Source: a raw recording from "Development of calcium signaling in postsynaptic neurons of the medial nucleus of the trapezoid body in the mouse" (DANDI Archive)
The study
The medial nucleus of the trapezoid body (MNTB) is an auditory brainstem relay of glycinergic neurons, each driven by a giant glutamatergic synapse, the calyx of Held. The authors image calcium in MNTB neurons in slices from mice aged one day to three weeks, spanning hearing onset (about day 12), while giving receptor agonists or trains of electrical stimuli.

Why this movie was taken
It is one of many recordings made to compare receptor-driven calcium signalling across ages. Here AMPA, an agonist of AMPA-type glutamate receptors, is applied to a slice from a male mouse at postnatal day 21. Widefield fluorescence of GCaMP (brighter when calcium rises). Left: fluorescence, uncorrected for bleaching. Right: change from the first 40 s, roughly corrected for bleaching (black -6.8%, dark grey none, white +20.3%); background not subtracted. 100 frames, about 6 s apart (every second raw frame), 0 to 595.1 s; pixels binned 4x4. Drug times and dose, and the scale, are not recorded. Motion is uncorrected: paired light and dark edges suggest tissue movement, slowly darkening cells may be bleaching, and horizontal bands or uniform shifts may be optical. The view may be rotated or mirrored. The recording was not chosen for its content and may be uneventful.

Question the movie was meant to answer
Does calcium in MNTB neurons at this age change when AMPA is applied, and if so, in which cells, when and for how long?

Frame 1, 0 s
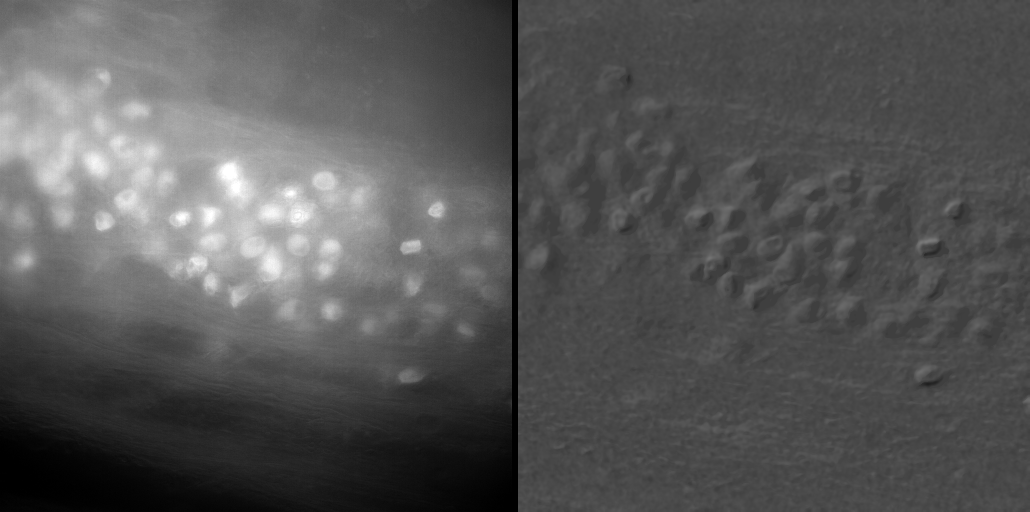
The medial nucleus of the trapezoid body is resting before any visible response. Its principal neurons form an oblique band of compact, rounded somata, densely packed toward one end and sparser toward the other, with fine fibre streaks around them that are probably trapezoid body axons. In the intact brainstem each neuron receives one calyx of Held, whose glutamate opens AMPA receptors on the soma and drives precisely timed spikes. The neuron then releases glycine onto its auditory targets.

At postnatal day 21, over a week after hearing onset, other work describes fast AMPA receptors, strong potassium currents that restrain firing, and abundant calcium-binding proteins. Bath AMPA bypasses the calyx's release and tests what the postsynaptic cell does with sustained receptor activation. Calcium could enter through calcium-permeable AMPA receptors or depolarisation-opened calcium channels, while desensitisation, buffering and extrusion would limit the rise.

GCaMP is already bright in many somata, but this reflects expression and focus as well as resting calcium. Some cells show a brighter rim around a dimmer centre, consistent with indicator excluded from the nucleus. In the change image no soma brightens as a whole; the paired light and dark edges fit slight tissue displacement, so this is a baseline without detectable calcium signals.

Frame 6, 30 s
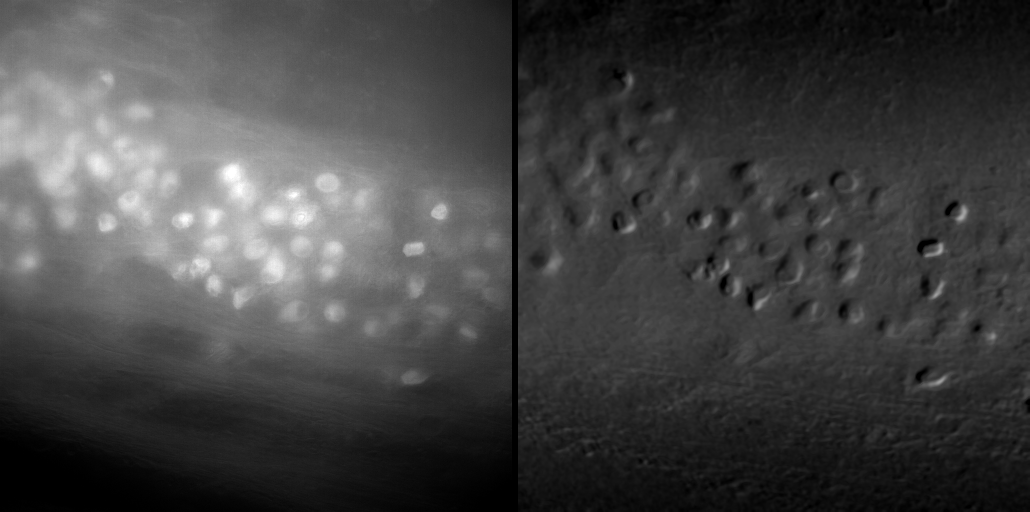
The MNTB neurons still show no calcium response that can be separated from movement. Between 18 and 24 s the slice begins to shift, and by 30 s somata across the whole nucleus have moved the same small way, each now with a dark crescent on its trailing side and a bright one on its leading side. A rise in cytosolic calcium should brighten the cell body as a whole, so these paired edges are displacement, strongest around the sharply focused, isolated cells. A change in bath flow could have moved the slice, but that is a guess and does not date AMPA's arrival.

At 30 s fluorescence also falls in horizontal bands above and below the nucleus, within one 6 s step. That is too abrupt for bleaching and ignores tissue boundaries, so it is probably optical rather than calcium falling in fibres or neuropil. A small AMPA-driven rise could be hidden beneath these changes.

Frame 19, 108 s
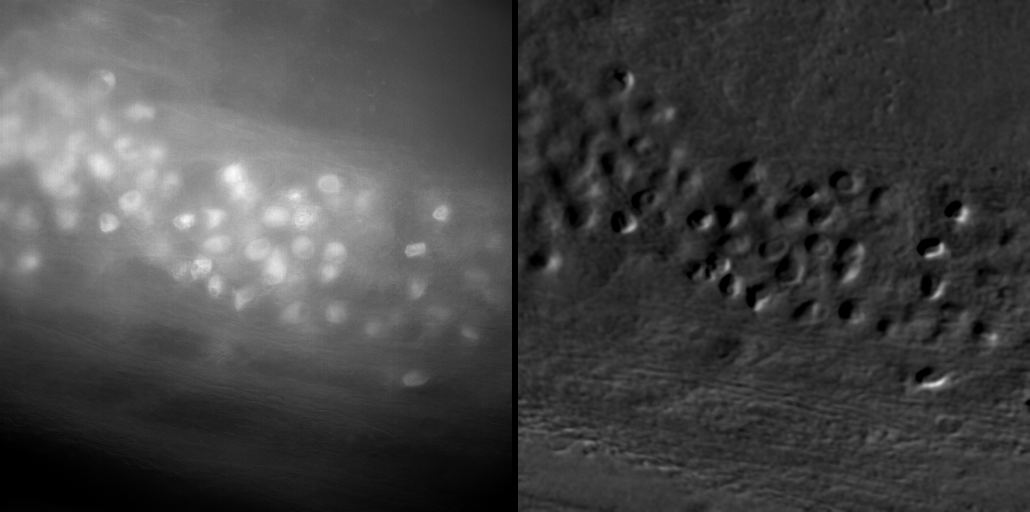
The MNTB neurons still give no detectable calcium rise: through 108 s no soma or group of somata brightens as a whole. If AMPA has already reached them, any calcium entry is too small to see here or is being cleared as fast as it enters; it may equally not have arrived, so this is not yet evidence of unresponsiveness.

Displacement eases slightly between 42 and 54 s, then a second step at 60-66 s enlarges it, and by 72 s the fibres below the nucleus also carry paired light and dark streaks. Cells and axons shifting together points to the whole slice moving rather than to swelling of individual neurons. By 108 s the dark sides of many somata outweigh the bright ones, most clearly in the crowded part of the nucleus. Gradual GCaMP bleaching or slight defocus is likelier than falling calcium.

The dark bands fade by 48 s, return at 60-66 s and again at 96 s, and are gone at 108 s. Each change takes one 6 s step and cuts straight across tissue boundaries, supporting their optical origin.

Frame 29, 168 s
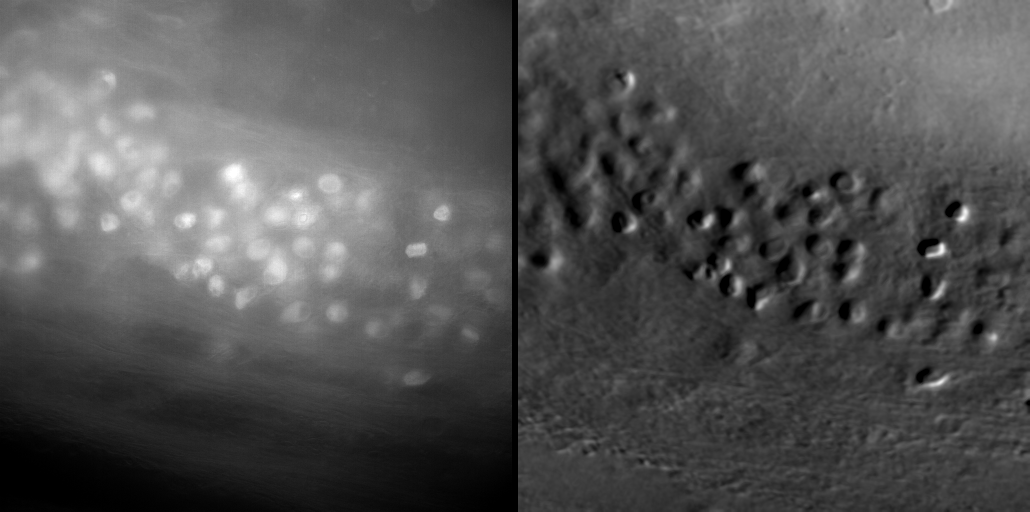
The slice now shows its first calcium response, probably AMPA reaching its receptors. Through 156 s the somata keep their paired edges and nothing rises. At 162 s the cell-poor tissue above the nucleus starts to brighten, beginning beside the sparser end, and by 168 s it is about 8% above its 156 s level. In the nucleus every measurable soma rises in the same step, by 2-3%.

The slice is almost still, so displacement cannot produce this. Unlike the straight bands at 114 and 138-144 s, the signal follows tissue: it falls off along the fibres bordering the nucleus and includes discrete cell bodies in the tissue above. A few MNTB somata rise above their surroundings: one at the upper edge of the crowded part, one at the lower edge mid-nucleus, and an isolated cell in the sparser part. Stray light would not select single cells. In four other AMPA recordings of this study fluorescence also begins to rise, weakly in one, at about 144-162 s.

Most somata brighten no more than the tissue around them, so part of their rise may be neuropil or scattered light. The stronger signal outside could come from neurons, neuropil or glia; in hippocampus, NG2 glia have calcium-permeable AMPA receptors (PMC3063786).

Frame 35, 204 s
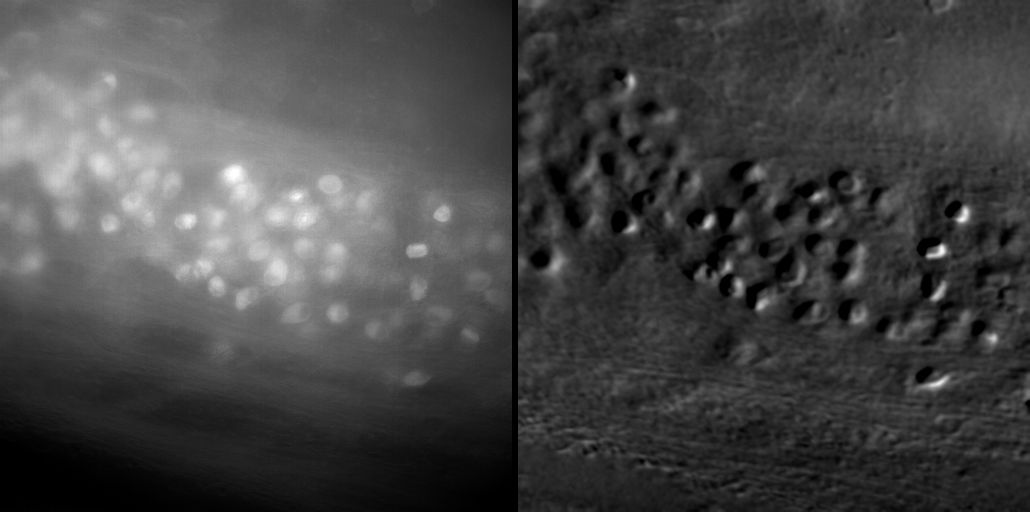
The calcium response peaks and then recovers across the slice. The tissue above the nucleus stays about 8% above its 156 s level until 180 s, apart from a brief optical dip at 174 s. The nucleus reaches about 3% at 174-180 s. Both then decline smoothly: the nucleus is down to half by about 195 s and within 1% of its earlier level at 204 s, while the tissue above still glows faintly.

A rise over one or two frames and a decay over tens of seconds fit calcium entering through AMPA receptors or depolarisation-opened channels and then being buffered and extruded. Washout, receptor desensitisation or inactivating calcium channels could each end the entry, and the movie cannot separate them.

Few somata stand out from the glow around them. The one at the upper edge of the crowded part peaks at 7-9% and fades with the rest, while those at the lower edge mid-nucleus and in the sparser part rise by about 5% and remain slightly brighter than their surroundings at 204 s. The rest rise and fall with the surrounding tissue, so at this age most somatic responses are small or partly masked by out-of-focus light.

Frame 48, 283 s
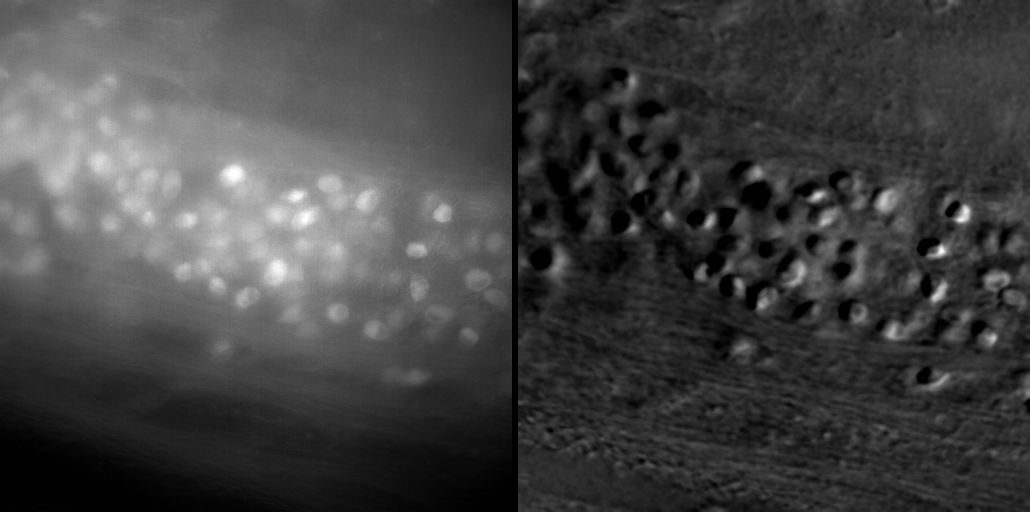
The AMPA-like calcium response is over in the MNTB by about 210-216 s and in the tissue above by about 228 s. A few neurons then brighten slowly, but a drift in focal depth explains this better than calcium. One soma near the upper edge of the sparser part of the nucleus brightens faintly by 216-228 s and climbs gradually to 283 s. Two or so at the far sparse end follow from about 240 s, mainly as bright rims around dimmer centres.

In the raw fluorescence these same cells sharpen as they brighten, as if rising into the focal plane. Meanwhile a soma in the middle of the nucleus darkens as a whole by 264-283 s, the isolated cell below the nucleus blurs, and the crowded end loses detail. Opposite changes in neighbours fit the slice tilting or sinking; the response at 162-180 s, by contrast, raised all the measured somata within two frames.

A slow, modest rise in the few brightening neurons cannot be excluded, perhaps a lasting effect of the agonist, but nothing separates it from the drift.

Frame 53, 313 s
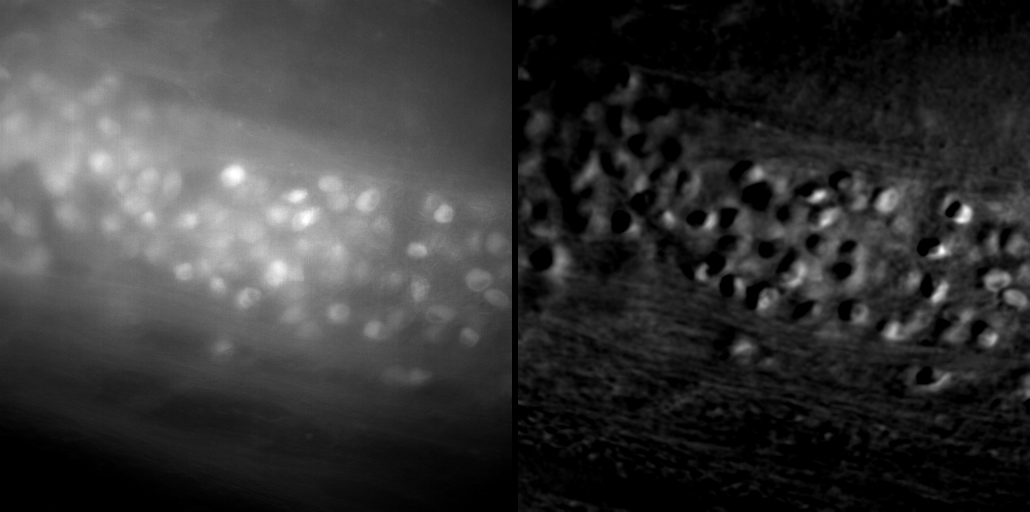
The MNTB neurons show no second calcium response through 313 s. The soma at the upper edge of the sparser part and one at its far end stop climbing and hold nearly the same level, while the other far-end cell still brightens gradually. Sustained calcium entry balanced by extrusion could produce a plateau, but a changed focal depth could do so too. The second fits better, because the cell that darkened mid-nucleus stays dark, and the whole slice steps sideways at 283-289 s and then partly back.

At 313 s the cell-poor tissue above the nucleus and the fibre tracts far below it darken abruptly, within one 6 s step, while the nucleus between them changes little. Like the earlier bands, this is probably optical: the dimming runs straight across the tissue, whereas the calcium response at 162-204 s followed the tissue border. It is not evidence that calcium fell in axons or glia.

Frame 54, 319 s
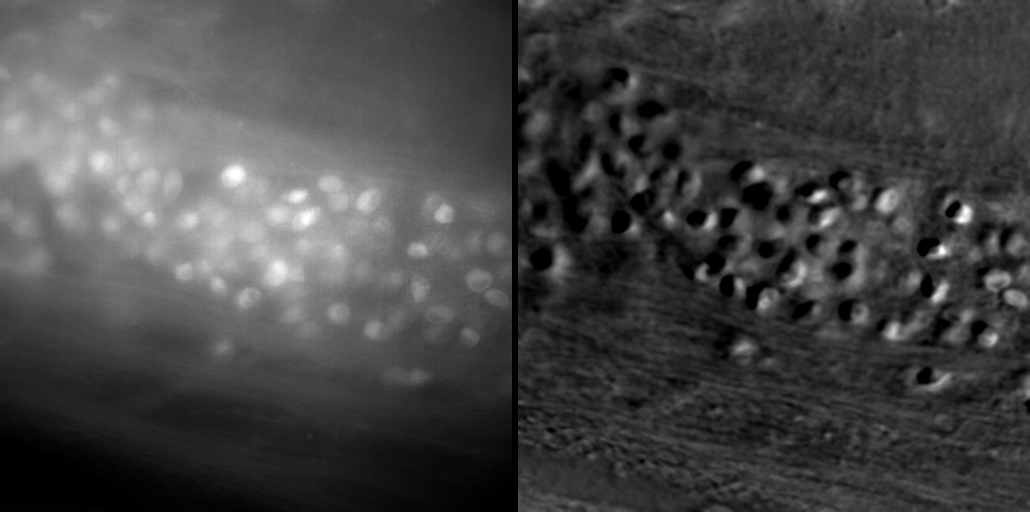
The MNTB neurons show no calcium response between 313 and 319 s. The cell-poor tissue above the nucleus and the fibre tracts below it return to near baseline within one 6 s step, reversing the darkening at 313 s. Axons, glia and neuropil would be unlikely to lose and regain calcium in such unison, so the recovery supports the optical reading. The somata change little through it, and the slight lightening between them probably belongs to the same shift.

The neurons at the upper edge and far end of the sparser part keep their raised level, the mid-nucleus cell stays dark, and the paired edges elsewhere hold. A small sustained calcium elevation left over from the response at 162-204 s remains possible in the few brighter cells, but they did not brighten with it, and their changed focus explains them better. No further somata join them, so there is no sign of a second response.

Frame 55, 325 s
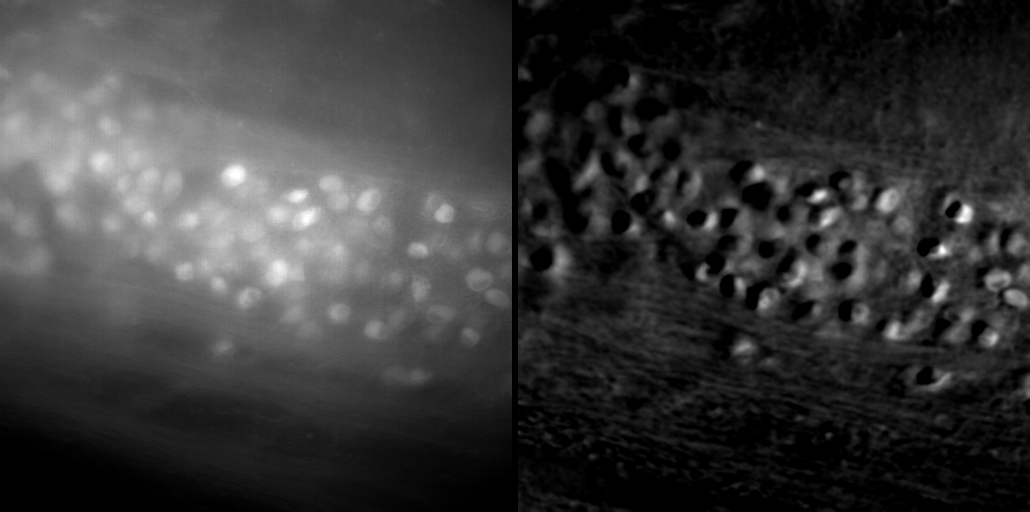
The MNTB neurons show no calcium response between 319 and 325 s. The brighter somata at the upper edge and far end of the sparser part keep their level, the mid-nucleus cell stays dark, and the paired edges on the other neurons are essentially unchanged, so neither calcium nor slice position has visibly moved on.

The cell-poor tissue above the nucleus and the fibre tracts below it darken again within one 6 s step, much as at 313 s, while the tissue between the somata dims only slightly. A fall, recovery and second fall within about 12 s, shared by such different tissues and strongest where fluorescence is dim, fits fluctuating light rather than calcium in axons or glia. A small signal in this weakly fluorescent tissue would be hard to detect against such swings. The brighter somata are more informative, and they give no sign of a second response.

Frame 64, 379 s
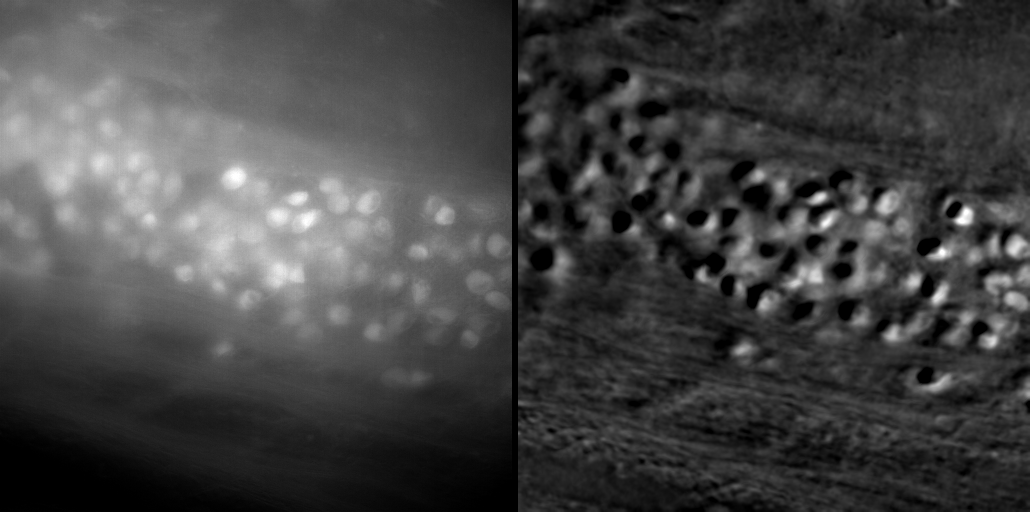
A few more MNTB neurons brighten slowly between 325 and 379 s, without a second rise as abrupt and widely shared as that at 162-180 s. One soma in the middle of the nucleus gains signal from about 343 s and stands out by 361-379 s, and another at the far sparse end climbs over the same period. Both changes outlast the flicker in the surrounding tissue. From about 367 s the nucleus as a whole also becomes 1-2% brighter, as a diffuse haze.

Renewed drift in depth remains likelier than AMPA-driven calcium entry. In the raw fluorescence other somata, including isolated cells in the sparser part, dim or soften meanwhile, and a previously bright far-end neuron looks less evenly filled. Slow calcium accumulation cannot be excluded, but the earlier response showed that these cells can rise together within 6-12 s.

The cell-poor tissue and fibre tracts lighten at 343 s, darken by 355-373 s and lighten again at 379 s, continuing the optical fluctuation without a matching response in the somata.

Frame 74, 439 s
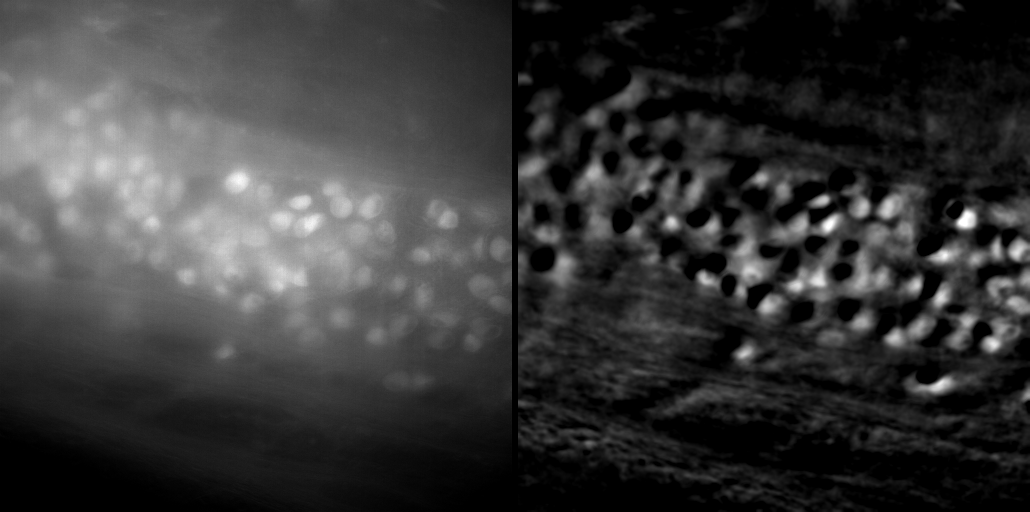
The MNTB neurons show no second abrupt, shared calcium response through 439 s. Slow movement continues: with sideways steps at about 403 and 427 s the dark sides of many somata widen while their opposite sides stay bright, and whole cells creep further in the same direction. The diffuse brightening of the nucleus gains about another 1% by 397-421 s and has gone by 439 s. A slow calcium change is possible, but it accompanies movement and blurring. The brightened neurons at the upper edge and mid-nucleus keep much of their signal, but some at the far sparse end lose most of theirs by 439 s and look more like rims around dim centres. This change of profile favours shifting position and focus over a sustained calcium elevation.

Between 427 and 439 s the cell-poor tissue above the nucleus and the fibre tracts below it darken by several percent, more strongly than in earlier dips, while much of the central nucleus changes less. Calcium falling simultaneously in axons, glia and neuropil is unlikely. Lost light, which weighs most in dim tissue, is likelier, and whether it recovers will test this.

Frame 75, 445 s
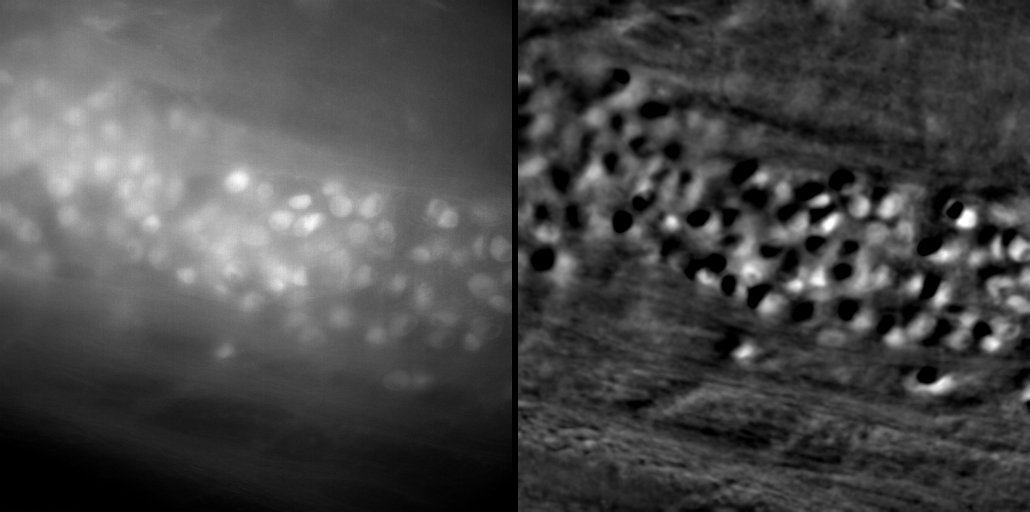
The MNTB neurons show no calcium response between 439 and 445 s. The cell-poor tissue above the nucleus and the fibre tracts below it recover most of their lost signal within one 6 s step, which is the test the last dip left open. Axons, glia and neuropil would hardly lose several percent and regain it together, so the recovery supports a passing loss of light rather than a fall in calcium.

At the crowded end of the nucleus, the dark areas around somata shrink back to compact, cell-sized patches. Part of the widening noted at 439 s was therefore this dimming added to the displacement, not movement alone. The remaining dark and bright pairs keep their positions, and the brighter somata mid-nucleus and at the upper edge hold about the same level. No further cell body brightens as a whole, so there is no second response like that at 162-204 s, although a small one could remain hidden under the displacement.

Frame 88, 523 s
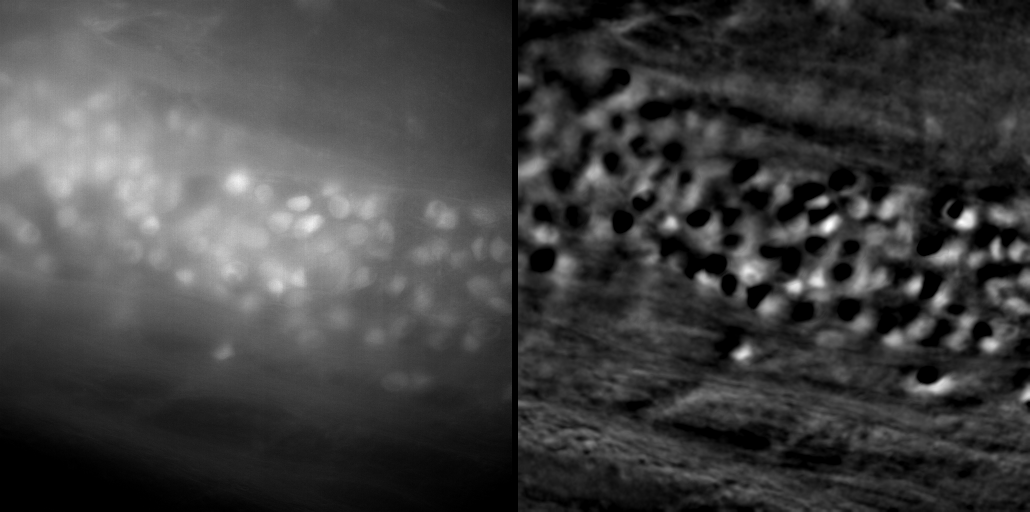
The MNTB neurons show no second shared calcium rise between 445 and 523 s. The brighter somata at the upper edge, mid-nucleus and especially the far sparse end fade, the far-end cells still look like rims around dim centres, and the dark and bright pairs on their neighbours keep roughly their places. No further soma brightens as a whole. The slice rocks back and forth slightly and somata lose sharpness in every part of the nucleus, so the fading fits cells leaving focus better than calcium being cleared.

The cell-poor tissue above the nucleus and the fibre tracts below it darken again at 451 s and, unlike in the brief dips, stay mostly dark until about 517 s, partly recovering by 523 s. The change at 451 s is as abrupt and straight-edged as the earlier bands, so sustained light loss is likelier than a lasting calcium fall shared by axons, glia and neuropil. Fibres above the nucleus look crisper as the crowded end softens, another sign that focus is shifting. A weak sustained response in individual neurons remains unresolved.

